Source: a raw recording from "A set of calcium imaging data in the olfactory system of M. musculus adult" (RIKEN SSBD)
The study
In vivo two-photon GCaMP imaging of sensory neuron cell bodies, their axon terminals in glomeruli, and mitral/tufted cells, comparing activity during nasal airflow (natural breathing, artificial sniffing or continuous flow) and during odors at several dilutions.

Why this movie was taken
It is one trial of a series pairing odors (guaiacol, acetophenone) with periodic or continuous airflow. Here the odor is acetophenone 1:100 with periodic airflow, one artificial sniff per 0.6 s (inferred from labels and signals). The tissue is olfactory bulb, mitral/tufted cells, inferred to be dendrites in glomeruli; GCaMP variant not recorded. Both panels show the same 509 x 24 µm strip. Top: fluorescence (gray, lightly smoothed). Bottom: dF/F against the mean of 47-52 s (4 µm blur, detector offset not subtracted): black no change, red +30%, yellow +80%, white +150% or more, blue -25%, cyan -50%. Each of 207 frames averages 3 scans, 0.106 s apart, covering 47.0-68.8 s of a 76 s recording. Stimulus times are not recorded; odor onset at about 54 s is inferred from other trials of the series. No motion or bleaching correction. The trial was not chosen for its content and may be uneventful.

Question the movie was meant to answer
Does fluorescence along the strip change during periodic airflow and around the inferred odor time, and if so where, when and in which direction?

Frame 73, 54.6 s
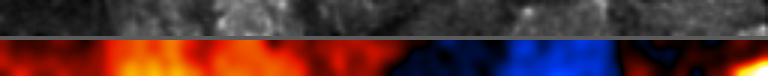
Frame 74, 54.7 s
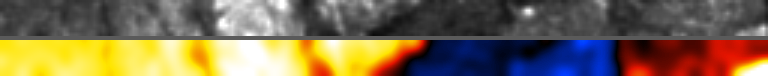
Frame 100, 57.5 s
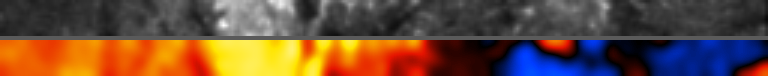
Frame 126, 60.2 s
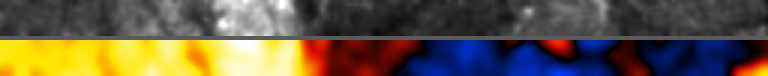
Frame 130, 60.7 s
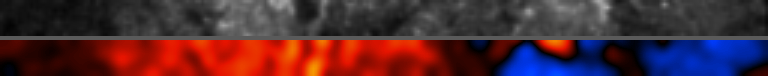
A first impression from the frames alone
The excited area changes outline within the sniff cycle: oblique edge at odor peaks, wider and nearly vertical edge in troughs. Seen: at 54.7, 55.0 and again at the 60.2 s peak, excitation ends along the oblique border, with low tissue beyond. In frames away from the peak (55.7 to 60.0 s, and 60.7 s) it extends past that border to a nearly vertical edge, filling a wedge that belonged to the opposite-phase side at baseline. The rest of the opposite-phase neuropil rises much less. Inference: the early and late responses may come from two overlapping sets of tufts or interneurons, so the 'phase switch' in the notes could be one population fading and another taking over instead of the same tufts changing timing. The notes do not describe this alternation.

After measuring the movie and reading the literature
Odor signal hands over between two outlines
In four of four acetophenone trials from one strip of mouse olfactory bulb, the odor first lights up a patch with a sharp slanted edge for about half a second, and then a differently shaped signal, beating out of step with strongly excited neighboring patches, spreads across that edge on every odor cycle that was measured; its cause is untested.

Limits first. Nothing here identifies cells, tests inhibition, or excludes axial movement; all trials come from one field, apparently one animal. Guaiacol was ten times more dilute than acetophenone, so odor and strength cannot be separated.

What happens. Before odor, glomerulus-like patches beat with the airflow, and the neuropil right of an oblique dark border (G4) beats in opposite phase to G1, G2 and G5. At acetophenone onset G1, G2 and G3, left of the border, light up together. For about half a second excitation largely stops at that border: G3 +77, lower wedge +1.7, G4 falling. From the second cycle the wedge fills at each G2 trough: 28 of 28 late cycles in four acetophenone trials, two in continuous airflow. The reader's description is right. A wedge drawn nearer the border shows some burst too (+4 to +8), so 'silent' would be too strong.

Could processing make it? The edge moves in raw difference as well as dF/F. Smoothing blurs the border, and averaging three scans leaves about six samples per cycle, which blurs timing but cannot put new signal beyond a border. Sideways shifts of the measured size change the wedge by about 1 unit or less, against 5-15. The strip excerpt hides where these structures lead. The near-vertical shape is partly a by-product: G4 is tonically lowered, so an equal swing there barely regains baseline.

Two footprints? Probably. With maps taken from one trial and fitted to another, all 12 pairings show the burst fading to 0.04-0.36 and the late map beating opposite to G2. Fine detail of the two maps does not match in 4 of 4 trials. Against this, coarse similarity is high in continuous flow (0.77, 0.85), the late map resembles resting brightness (0.61-0.65), and whether a remnant of the burst follows the cycle came out inconsistently. G3 itself flips phase, so retiming of some of the same tufts stays open. I therefore support two components, but not a proven change of cells.

Guaiacol 1:1000 gives a weaker G3 burst and no clear wedge signal (9 of 14 cycles positive, mean below 1).

Print. Different timing among neurons of one glomerulus is known (PMC6597857), as are border shells of mixed responses and drive changing over inhalations. What remains is the handover of outline in this field. The likely source (Iwata 2017) could not be read. Practical caution: a glomerular ROI's 'phase switch' can mix components.

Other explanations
(a) Same tufts retimed: G3 flips to the opposite phase in 4 of 4 acetophenone trials (r with G2 -0.89 to -0.94), and smoothed maps match (0.71-0.83). Against: fine detail does not match and the wedge responds mainly late. Likely contributor in G3 (40%); 10% alone.
(b) Movement or focus: against: measured lateral shifts are too small; periodic air before and after odor gives +2 only; it persists in continuous airflow. Odor-triggered axial movement untested. 5%.
(c) dF/F display: the normalization exaggerates the edge and the tonic G4 drop gives it its vertical shape; raw difference still shows extra wedge signal. 5% alone.
(d) Out-of-focus light from deeper dendrites: for: breadth over three regions and into G5 in continuous flow; untested without depth. 30% as a contributor.
(e) One strengthened G4 signal: for: W-G4 late r 0.90-0.98 in the four acetophenone trials, opposite phase at baseline. Against: W/G4 amplitude goes from 1.8/3.5 to 7.3/5.9. 20%.
(f) Strength rather than odor identity: guaiacol was ten times more dilute and drives G3 less (+19 vs +77). Cannot be separated.

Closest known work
Nearest opened: PMC6597857 (passages), Short and Wachowiak 2019: artificial inhalation with two-photon GCaMP; neurons of one glomerulus have distinct inhalation-linked timing, and PG somata appear around glomeruli in response maps. Left as new: only the within-trial handover of outline across a border, in 4 trials of one field.
PMC8059884 (passages): facilitating, adapting and suppressive drive over inhalations, odor-dependent in the same glomerulus; whole-glomerulus signals.
PMC3578271 (passages): ON, OFF and inhibited juxtaglomerular cells within 20 µm of a glomerular border; not sniff-resolved.
PMC10957668 (passages): review; mitral and tufted cells fire at different respiratory phases.
PMC7378796 (passages): sniff-locked OSN, mitral and tufted signals; no spatial handover in passages read.
Iwata 2017 Neuron: not available.

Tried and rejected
Scripts failed in checks (missing module) and 13 (unsupported argument); redone in checks. NMF at k=3 used as illustration only. An early population strongly alternating with the late one in phase with G2 was not supported: within-trial r -0.15, 0.10, -0.11, -0.13, cross-trial -0.77 to +0.48; the wide spread means that a weak one cannot be excluded. The vertical edge as the limit of the late signal was rejected: the swing crosses it. The guaiacol edge measure sits at its floor in late odor because G3 is not excited, so only wedge brightness counts as a control. Guaiacol frames are offset by 2.5-3 px and dimmer in W (8-9 vs 13-14.5), corrected by alignment in a check. Guaiacol lists cut off in checks.

